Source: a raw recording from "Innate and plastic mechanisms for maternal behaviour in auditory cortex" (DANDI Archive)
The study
Mouse pups away from the nest emit ultrasonic distress calls, and virgin females can learn to retrieve them while co-housed with a mother and litter. The authors image calcium in excitatory or inhibitory neurons of the auditory cortex of female mice during tones, recorded pup calls and calls morphed in tempo, asking how much cortical sensitivity to calls is innate and how experience and oxytocin shape it.

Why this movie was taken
It is one of many recordings made at baseline, at first retrieval and 24 h later, to compare responses across experience. This C57BL/6 virgin was co-housed, tested for retrieval every 12 h, and imaged in vivo 24 h after first retrieving. Pup calls with changed intervals between syllables were played; sound times are not stored. The session label contains '61fset', probably call 61f, listed as a prototype; its numbers are unexplained. One grey panel: two-photon imaging of a calcium indicator (type not recorded) in inhibitory neurons; brighter means more calcium. Excerpt of raw frames 765-998 of 2020, 3.9 frames per s, 0 to 59.14 s. A 3-frame running mean (0.8 s) and slight smoothing blur fast onsets. No motion or bleaching correction; fixed contrast; scale not recorded.

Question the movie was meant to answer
Does calcium in these inhibitory neurons change while tempo-morphed pup calls are played, and if so, in which cells and when?

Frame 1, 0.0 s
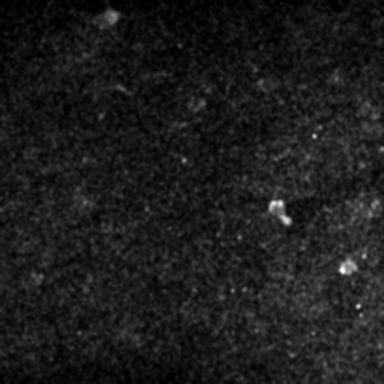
The inhibitory neurons of this virgin female's auditory cortex are sparse GABA-releasing cells scattered among unlabelled excitatory neurons, so only a few somata stand out here from a dim background that probably includes their fine processes. In auditory cortex generally, thalamic and local excitatory input drives such cells, and their GABA limits how strongly and how long excitatory neurons fire, which can sharpen the timing of responses to repeated syllables. Spikes open voltage-gated calcium channels, and the indicator reports the resulting calcium, which typically decays over hundreds of milliseconds or longer, so it will follow bouts of activity rather than single spikes. The recording asks whether these cells respond as call tempo changes, one day after she first retrieved pups.

At the start, two cells carry the strongest signal. One has a bright rim, a dimmer interior that suggests an indicator-poor nucleus, and a stubby extension that is probably a proximal dendrite, though a small neighbouring cell is possible. The other has a similar soma with one intense spot at its edge. A third soma is moderately bright, and several others are barely visible. High calcium, strong indicator expression or better focus could each explain these differences, so one frame cannot say which cells are active.

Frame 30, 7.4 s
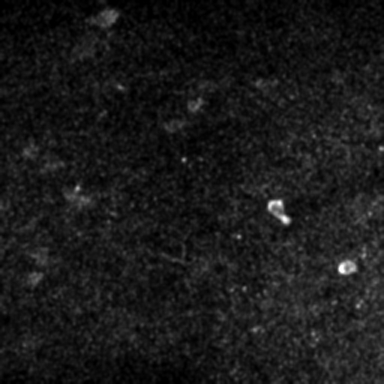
The inhibitory neuron with the stubby extension gives a first brief candidate calcium rise, probably from a few spikes. Its soma gains about half its signal by 1.3 s together with the extension, keeps its outline and is back near its starting level by 2.0 s, while the rounded neuron barely changes. A short burst with calcium cleared over the next second would look like this, although a small focus change could add to it.

The sharp dimming of the same cell at 4.9 s, reversed by 5.6 to 6.1 s, has another cause. A pause in firing could lower its calcium, but its rim breaks up, fixed puncta across the field fade with it, a dim rounded soma sharpens to nearly twice its usual signal and a fine branched process comes into view. Loss of some structures as others appear fits brain tissue shifting through the thin imaging plane, probably from breathing or body movement.

The rounded neuron later shows a more complete cytoplasmic ring around its dim, nucleus-like centre; better focus explains its slight brightening as well as calcium does. The extension fades and recovers with its soma, which fits a proximal dendrite without excluding a neighbouring cell.

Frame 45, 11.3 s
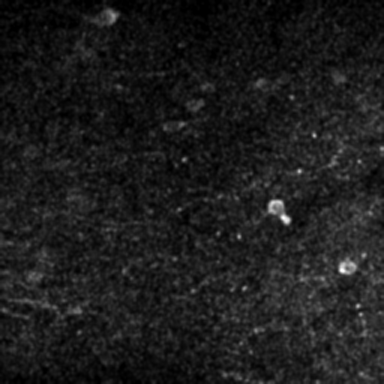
The inhibitory network shows more of its wiring by 11.3 s, and the neuron with the stubby extension gives another brief candidate calcium rise. Its soma brightens by about half from 9.2 to 10.2 s and loses most of this by 11.3 s, with the extension following and the rounded neuron staying flat. Part of the climb is recovery of focus, since both bright neurons and several fixed puncta dim together around 8.7 to 9.2 s. The puncta are then steady while the cell falls again, so a short burst of spikes followed by clearance probably contributes.

Thin, partly beaded processes emerge across the field, most clearly from about 10.8 s. They are probably dendrites and axons, and some beads may be GABA-releasing boutons. Calcium entering active neurites could make them visible. However, the fine branched process seen at 7.4 s and a dim, irregular cell fade, while other dim somata sharpen, so a slower change of imaging depth explains the mixture better than network-wide excitation. Neither bright neuron rises in step with the neurites, which weakens the case for a shared burst.

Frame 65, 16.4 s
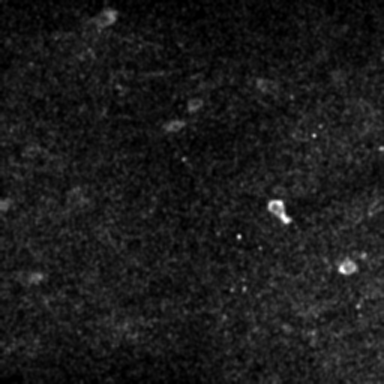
The inhibitory neuron with the stubby extension gives its best candidate calcium rise so far. Its soma and extension brighten together at about 12.0 to 12.5 s and fall back by 13.8 s, while the other bright neuron changes far less. A brief burst of spikes could do this, with calcium entering both soma and proximal dendrite. Some neurites disappear at the same moment, so focus could still contribute. The cell is briefly brighter again at 16.4 s, but a nearby punctum also sharpens then, so that rise is less convincing. The neck between soma and extension now looks continuous, which favours a dendrite over an abutting cell.

Three dim inhibitory neurons then become active over the same few seconds. From 14.6 s an elongated soma rises to more than twice its earlier level, and a small oval soma and another cut by the edge of the field rise with it. The elongated soma is already falling at 16.4 s, while the other two stay high. Shared excitatory drive to these cells is likely, since close neighbours do not follow; the elongated cell's neighbour even dims at 15.6 s. The fine neurites are largely gone by 13.8 s, so some change of depth continues. Without sound times, none of these changes can be tied to a call.

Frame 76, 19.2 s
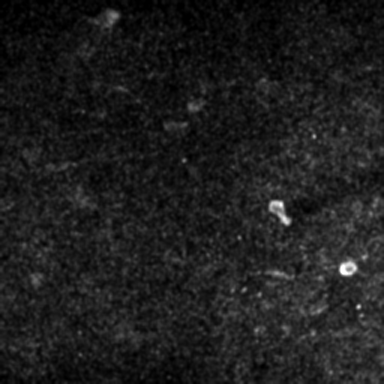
The rounded bright inhibitory neuron ends this interval with a possible calcium rise, but a shift of the optical section through its soma explains much of the change. Its interior looks partly filled around 17.9 s, then its cytoplasm forms a bright, closed ring around a dark, nucleus-like centre by 19.2 s. A plane moving from near the cell's cap toward its middle would do this; calcium rising in indicator-filled cytoplasm could add to it.

The neuron with the stubby extension dims between 17.4 and 18.2 s and only partly recovers, so the two cells do not rise equally. That leaves room for cell-specific firing, yet the elongated soma also fades and returns with a changed outline, and a short neurite appears by 19.2 s between the two bright cells, both pointing to movement. A row of beads beside the rounded neuron, clearest at 16.9 to 17.4 s, is probably a varicose neurite crossing the plane; whether it belongs to this cell is unclear.

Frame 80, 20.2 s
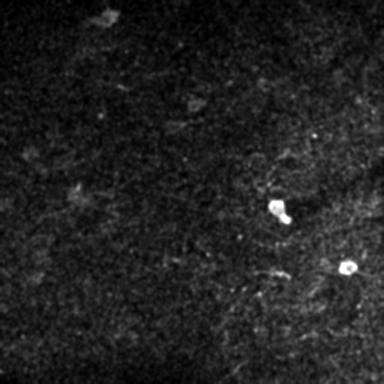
The inhibitory neuron with the stubby extension now shows a candidate calcium rise stronger than the one at 12.0 s. Its soma and extension brighten together from 19.5 s and stay bright through 20.2 s, when the soma is about 70% above its level at 19.2 s and its dimmer interior also lightens. A burst of spikes admitting calcium throughout the cell could do this. The rounded neuron holds steady until about 20.0 s, then its ring thickens and its centre partly fills, so its rise begins later.

Excitatory drive reaching both cells is plausible, and the diffuse neuropil around them brightens over the same second, as calcium in many fine inhibitory processes would make it do. The optical section is also shifting, however: fine neurites appear beyond the first cell, the short neurite between the two sharpens and bends, and the elongated soma and a punctum near the rounded neuron fade. Calcium plus movement is therefore likelier than either cell's firing alone.

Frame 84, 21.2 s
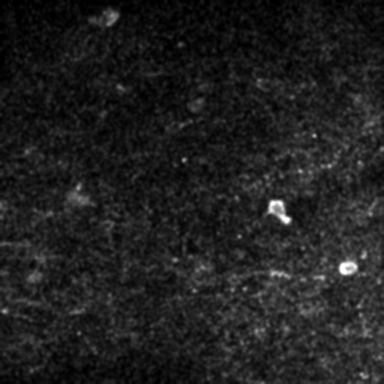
Both bright inhibitory neurons now pass the peak of the candidate calcium rise and begin to fall, a brief shared course that fits a burst of spikes followed by calcium clearance. The cell with the stubby extension stays bright to about 20.7 s, then its soma and extension dim together and its darker interior returns by 21.2 s. The rounded neuron peaks around 20.5 to 20.7 s, its centre almost filled, before its ring reopens. Its rise therefore still looks later, but calling it smaller was premature, since the brightest cytoplasm may be clipped by the fixed contrast.

The neuropil around them also dims by 21.2 s, which could reflect falling neurite activity. However, the curling processes beyond the first cell vanish as beads and long neurites appear elsewhere, so the section is still moving. A segment lining up with the short neurite emerges toward the rounded neuron, probably part of the same process. Common excitatory drive remains plausible, but not separable from movement.

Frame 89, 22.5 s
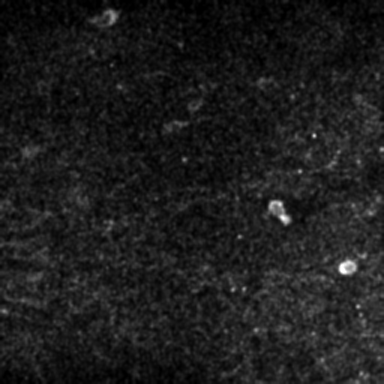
The inhibitory neuron with the stubby extension keeps losing signal, a decline of more than a second that fits calcium being pumped out and buffered after a burst. Its rim and extension dim gradually to 22.0 s, then more clearly by 22.5 s, when the soma has lost about half its peak signal. The rounded neuron falls less and unevenly: its ring weakens around 21.8 s, and its centre looks partly filled again by 22.5 s. The two cells therefore do not share one simple decay, which weakens the case for a common drive.

The section is still changing depth, so clearance cannot be the only cause. The neurite between the two cells fades almost completely and an irregular dim soma disappears, while a pair of puncta sharpens, an elongated profile emerges among the dim somata, and the soma at the edge of the field shows a darker, nucleus-like centre. Those gains argue against a general fall in inhibitory activity. No new calcium rise is convincing here.

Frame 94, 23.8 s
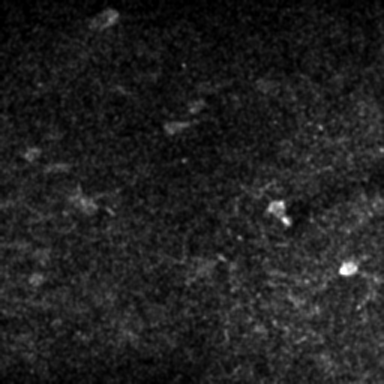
Brain tissue moves through the imaging plane again, so most of this change is different parts of inhibitory neurons entering view rather than calcium rising. From 23.6 to 23.8 s an irregular cell with radiating, probably dendritic processes emerges, along with a rounded soma, an elongated profile and a diffuse soma among the dim cells. Meanwhile the paired puncta and the curved beaded process fade, and the soma at the edge of the field loses its clear dark centre. Such an exchange, fast at the end, is hard to explain by firing alone.

The rounded neuron's ring weakens until about 23.0 s, then its centre fills and one side brightens by 23.8 s. A section passing toward the cell's cap would do this, though a small calcium rise could add to it. The other bright neuron becomes angular and its interior lightens while its extension narrows, again favouring movement.

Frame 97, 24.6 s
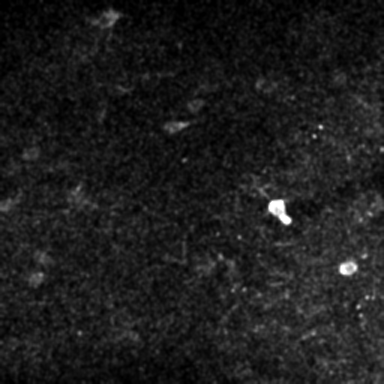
The inhibitory neuron with the stubby extension shows one of its strongest candidate calcium rises so far, probably from a burst of spikes. Its soma and extension brighten together from 24.1 s and are near the display limit by 24.3 to 24.6 s, with only a small dimmer patch left inside. The paired puncta that sharpened at 22.5 s, when this cell was dim, are back now that it is bright. If they mark a similar depth, focus alone explains the rise poorly.

The rounded neuron instead loses its filled centre and its ring reopens, so the two cells do not rise together. Its change fits the section moving back toward its middle, as does the row of beads sharpening beside it while the irregular cell with radiating processes fades. Movement therefore still contributes. A fine process now seems to reach the first soma opposite its extension, probably another dendrite. Without sound times, this rise cannot be assigned to a call.

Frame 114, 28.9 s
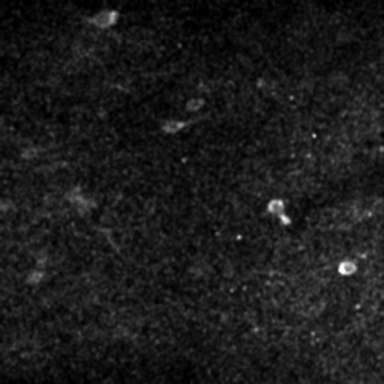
The inhibitory neuron with the stubby extension probably clears calcium after its burst. Its soma and extension stay bright to 25.3 s, fall together through 26.1 and 26.6 s, then level off from about 27.4 s, leaving a thin rim around a dim, nucleus-like centre and about half the peak signal. The cell keeps its outline throughout, and the rounded neuron holds a bright ring with only a brief filling near 26.6 s. This decay over a couple of seconds in one cell strengthens the case that the rise at 24.6 s was largely its own activity, perhaps ended by falling excitatory drive.

The small oval soma joins in. It rises from 24.8 s to about three times its usual level at 25.3 s, stays raised to 26.6 s and fades by 27.4 s, with the same outline dim or bright; earlier, with similar surrounding structures in view, it was about a third as bright. A real calcium rise is therefore likelier than focus. The soma cut by the edge of the field rises with it and again at 26.6 s, so the two probably share input. Depth still drifts: the fine process opposite the extension and one of the paired puncta disappear, and an angled neurite is lost after 27.4 s. Several diffuse somata that brighten and fade together over these seconds are probably just passing through the plane.

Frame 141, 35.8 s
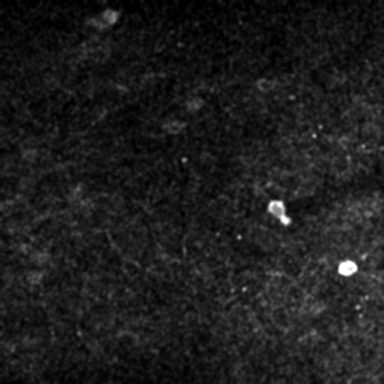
Several inhibitory neurons brighten together near 30.5 s, the clearest sign so far of a drive shared across the field. The small oval soma peaks at 30.2 s and the soma cut by the edge of the field at 30.5 s, each several times its baseline. The neuron with the stubby extension nearly doubles by 30.7 s, and a previously faint triangular soma reaches about four times its usual level by 31.0 s, with a smaller rise in the rounded neuron. Most lose half of this within another second. Fixed puncta stay steady, so a synchronous burst and clearance explains it better than focus. Sound or a change in arousal could supply the drive.

The rounded neuron then acts largely alone. It peaks modestly at 32.3 s and dims to a greyer ring near 34 s, where fading puncta show another shift of depth. From 35.3 s it climbs until its cytoplasm is at the display limit and its centre almost filled at 35.8 s. The neuron with the extension gains far less, which suggests separate firing. The diffuse neuropil brightens with it, and thin neurites emerge; they could be filling with calcium, though some depth drift remains. A filled centre can accompany dim or bright cytoplasm, so brightness is the better sign of calcium.

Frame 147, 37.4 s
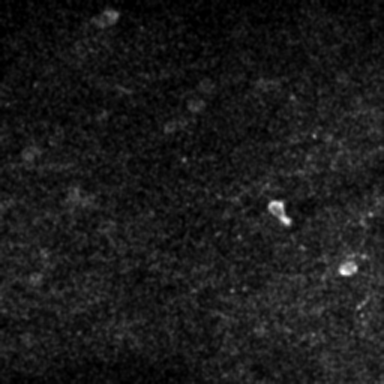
The rounded inhibitory neuron comes down from its candidate burst, probably as firing slows and calcium is pumped out and buffered. Its cytoplasm stays at the display limit to 36.4 s, which hides the true peak, then falls steadily from 36.6 s to a grey, unevenly filled profile by 37.4 s. The neuron with the stubby extension keeps nearly the same brightness, so a field-wide loss of signal cannot explain the fall, and the separate activity of the two cells is supported.

Movement probably deepens the later part of the decline. From about 36.6 s the puncta near the rounded neuron weaken, and by 37.1 to 37.4 s a thin beaded process replaces them, while several dim somata elsewhere become rounder. The thin neurites seen at 35.8 s also fade as the cell dims, which fits either shared activity ending or a change of depth. The extension now joins its soma through a broader neck, leaning back toward a dendrite.

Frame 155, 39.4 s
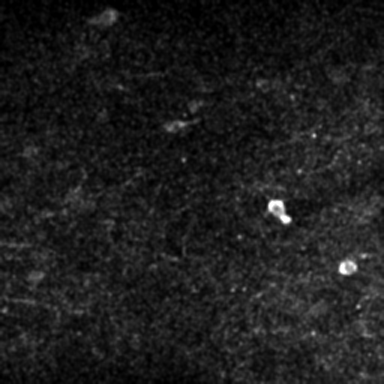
Both bright inhibitory neurons begin a candidate calcium rise together, as they did near 20 and 31 s. The neuron with the stubby extension dims slightly to 38.7 s, then its rim and extension brighten by 39.2 s and approach the display limit by 39.4 s. The rounded neuron's ring reopens from 38.1 s without much gain, then rises modestly over the same last steps. Common excitatory drive, from sound or a change in arousal, could recruit both.

Thin neurites appear widely from 38.7 s, and the dim elongated soma roughly doubles and shows a tapering process, probably a dendrite, by 39.2 s. Calcium entry across the inhibitory network could do this, but its close neighbour does not brighten with it and several rounded dim somata blur, so depth shifts too. The paired puncta stay visible throughout, which limits that shift locally. The extension again brightens in step with its soma, as a proximal dendrite would, although a coupled neighbouring cell could do the same.

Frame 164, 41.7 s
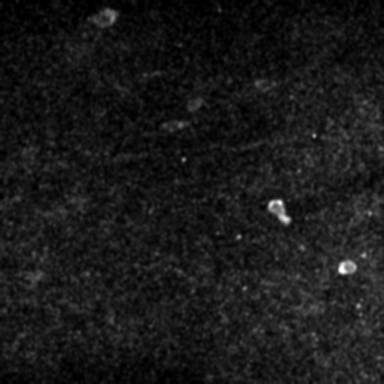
The neuron with the stubby extension passes from a sustained candidate calcium rise into decline, as expected if its firing slowed and calcium was then cleared. Its rim and extension stay near the display limit to 40.5 s, dim together by 41.0 s and keep falling to 41.7 s, leaving a grey interior and about a third less signal. The rounded neuron had finished first: its smaller rise is over by 40.2 s, and it then stays nearly level. The shared rise at 39.4 s therefore ends at different times in the two cells, through shorter firing or faster calcium handling in one.

Diffuse neuropil around these cells is also raised at 39.9 to 40.5 s and fades by 41.5 s, perhaps reflecting calcium in many fine inhibitory processes. Depth changes too, mostly late: the parallel neurites far across the field fade after 41.0 s, a long thin process emerges by 41.7 s, and the soma at the edge of the field regains its dark centre. The elongated soma peaks near 39.7 s and has lost its signal and tapering process by 40.5 s, while the bright neuron held its own, so they did not share one time course.

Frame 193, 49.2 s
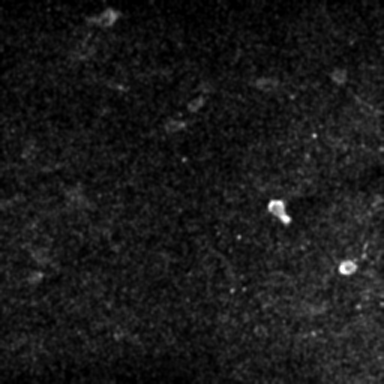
The inhibitory neuron with the stubby extension reverses its decline and climbs in steps, more like repeated bursts outpacing calcium clearance than one slow rise. Its soma and extension are still grey at 43.0 s, recover partly by 44.0 s, step up at 46.3 s, slip back by 47.4 s, peak near 48.1 s at almost twice their starting level, and remain fairly high at 49.2 s. At 46.6 s the rounded neuron and nearby puncta look much as they did at 41.7 s, yet this cell is clearly brighter, so focus alone explains the rise poorly.

The rounded neuron follows another course: it dims by 44.3 to 45.6 s and brightens only by 49.2 s, when its ring reopens and a beaded neurite sharpens beside it, so its gain may be partly depth. The elongated soma gives brief rises near 42.8, 46.9 and 48.3 s. The small oval soma rises with the first two, and the soma cut by the edge of the field with the first, as these cells did around 15 s. They probably share an input the two bright neurons do not follow. Without sound times, drive from calls and drive from arousal cannot be distinguished.

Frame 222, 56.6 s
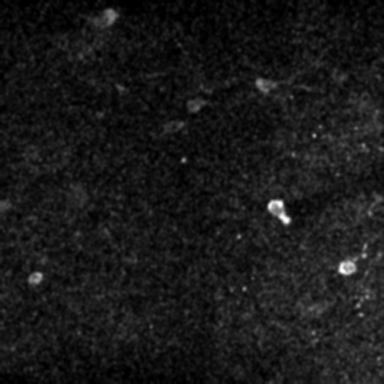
Several inhibitory neurons brighten together near 56 s, probably under another shared bout of excitatory drive. The small oval soma begins to rise by 55.3 s and reaches about three times its baseline at 56.3 s, with a bright ring around a dark, nucleus-like centre. The soma cut by the edge of the field and the neuron with the stubby extension peak at almost the same time, and the triangular soma doubles in the last steps with a thin process beside it. These are the cells that rose together near 30.5 s. The oval soma has the same outline dim and bright, and fixed puncta stay mostly steady, so calcium explains its rise better than depth does.

The rounded neuron gives its own transient earlier. It gains about half its signal from 50.9 to 52.2 s and is back to a greyer ring by 53.8 s; with similar surrounding structures in view at 48.4 s it was far dimmer, which favours a burst and clearance. The neuron with the extension is high to 51.7 s, loses about a third by 54.3 s, recovers by 56.1 s and is falling again at 56.6 s. That repeated rise and fall suggests bouts of spiking rather than one sustained state.

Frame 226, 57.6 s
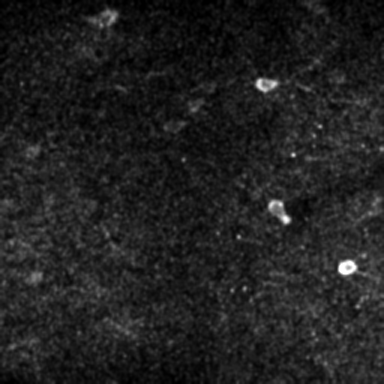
Activity passes from one set of inhibitory neurons to another. The neuron with the stubby extension loses about 40% of its soma signal from its peak at 56.1 s to 57.3 s, with a smaller loss in the extension. Over the last second the rounded neuron gains about 40%, its cytoplasm reaching the display limit around a small dark centre at 57.3 to 57.6 s, and the triangular soma more than doubles. Shared excitatory drive could recruit those two while the first cell falls silent, perhaps under GABA from other inhibitory cells. Near 32 s, when similar surroundings were in view, the first cell was brighter, so its fall probably includes a true loss of calcium.

The small oval soma keeps fading, as calcium clearance after its rise at 56.3 s would produce. Diffuse neuropil brightens across the field from 57.1 s, which could be calcium in many fine inhibitory processes. The section also moves: beads beside the rounded neuron fade, other puncta and neurites sharpen, and the soma at the edge of the field regains its dark centre. Depth may therefore add to the opposite changes, but it does not readily explain a doubling in a cell whose outline stays the same.

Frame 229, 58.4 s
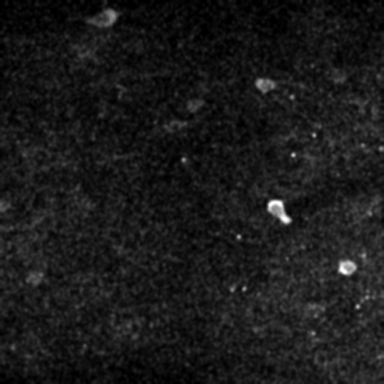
The triangular inhibitory neuron completes the largest relative calcium rise so far, reaching about six times its usual level at 57.9 s and losing half of it by 58.4 s. A strong burst of spikes followed by clearance fits this, because its outline stays the same and fixed puncta remain steady. Surrounding structures resemble those of its flare near 31 s, so a favourable depth may add to the signal, but at that similar depth it was then much dimmer.

The rounded neuron peaks slightly earlier, at 57.6 s, and falls by about a third by 58.4 s, turning grey with a partly filled centre. The neuron with the stubby extension climbs from 57.9 s as these two decline. Inhibitory cells often suppress one another, so alternating firing is a reasonable explanation, with calcium cleared from two cells as spikes admit it to the third. Independent drives would look the same in a single exchange. The diffuse neuropil also dims from 58.1 s, consistent with calcium falling in fine processes. Several neurites near the triangular cell fade and the soma at the edge of the field fills out with a tapering process, so some movement continues.

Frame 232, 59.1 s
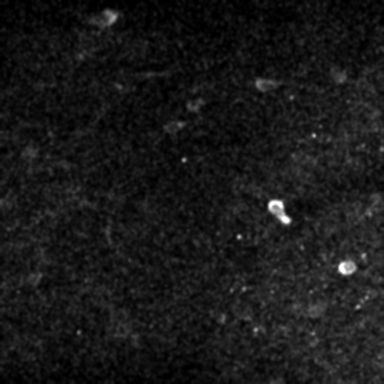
The inhibitory neurons settle after the exchange, with no new rise. The triangular soma keeps fading to a tapering profile, still near twice its baseline, as calcium clearance would produce, and the small oval soma returns to its resting level. The rounded neuron is grey at 58.6 s and regains only a little by 58.9 s; a few spikes or a small change of depth could each do that, since new puncta appear and the soma at the edge of the field loses much of its process in the same step. The cell with the stubby extension stays high, its extension brightening slightly with it.

Over the excerpt, calcium probably changes in at least five inhibitory neurons. The cell with the extension gives repeated rises, strongest at 24.6 s. The rounded cell peaks near 36 and 52 s largely alone. The oval and edge-cut somata rise together, notably at 30.5 s, and the triangular soma is nearly silent except near 31 and 58 s. Separate schedules with occasional shared events suggest different inputs plus a common drive. Without sound times, none can be assigned to a call or tempo.

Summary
Sparse inhibitory neurons in auditory cortex release GABA onto their neighbours, limiting and timing excitatory responses to sound. Spikes admit calcium, which the indicator reports with a lag. Two somata are always bright; several dim ones flare briefly. Lateral drift is about a pixel at most, but brain tissue also moves through the optical section, most clearly near 5, 9, 18, 24 and 34 s.

The neuron with the stubby extension rises repeatedly, at about 1.3, 10.2, 12.3, 20.7, 24.6, 30.7, 40 and 48 s, and is then mostly high with falls at 54.3 and 57.3 s. The rounded neuron peaks near 20.7, 31, 36, 52 and 57.6 s. A small oval soma and one cut by the edge of the field rise together near 15 to 17, 25 to 27, 30.5, 43 and 56 s, partly joined by an elongated soma. A triangular soma is quiet except near 31 s and at 57.9 s, when it reaches about six times its usual level. The strongest shared event is at 30 to 31 s, when five of these cells rise within about a second.

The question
Yes, in part. Calcium probably changes in both bright neurons and in several dim ones. The best evidence is the extension cell at 24.6 s with decay to 28.9 s; the rounded cell at 36.1 and 52.2 s; the oval soma at 25.3, 30.2 and 56.3 s; and the triangular soma at 57.9 s. These cells mostly keep their outlines while brightening, most fixed puncta stay in view, and similar surrounding structures at other times often accompany a dimmer cell. Focus explains the dip at 4.9 s and probably several diffuse somata. Clipping hides peak sizes in the two bright cells. Without sound times, the movie cannot show whether any rise was evoked by a call or depended on tempo.

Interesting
1. The oval and edge-cut somata share their timing closely (correlation 0.81, higher than for any time-shifted comparison), while the two bright cells are only weakly correlated (0.32). In visual cortex, inhibitory neurons of the same subtype are more correlated with one another (PMC9279161), so these could be like types or share inputs. Confidence is fairly high for the shared timing, low for its cause. Motion-corrected traces over repeated trials and later subtype staining would test this.

2. Around 57 s the extension cell falls as the rounded and triangular cells rise, then recovers as they decline. Mutual inhibition or separate drives could do this, with movement adding to it. Confidence is moderate that calcium changes, low in the cause. Repeated exchanges and paired recording would be needed.

3. The extension brightens and dims with its soma through nearly the whole excerpt (correlation 0.89), which favours a proximal dendrite over an abutting cell. An electrically coupled neighbour could also do so. A depth stack with a structural label would resolve the anatomy.

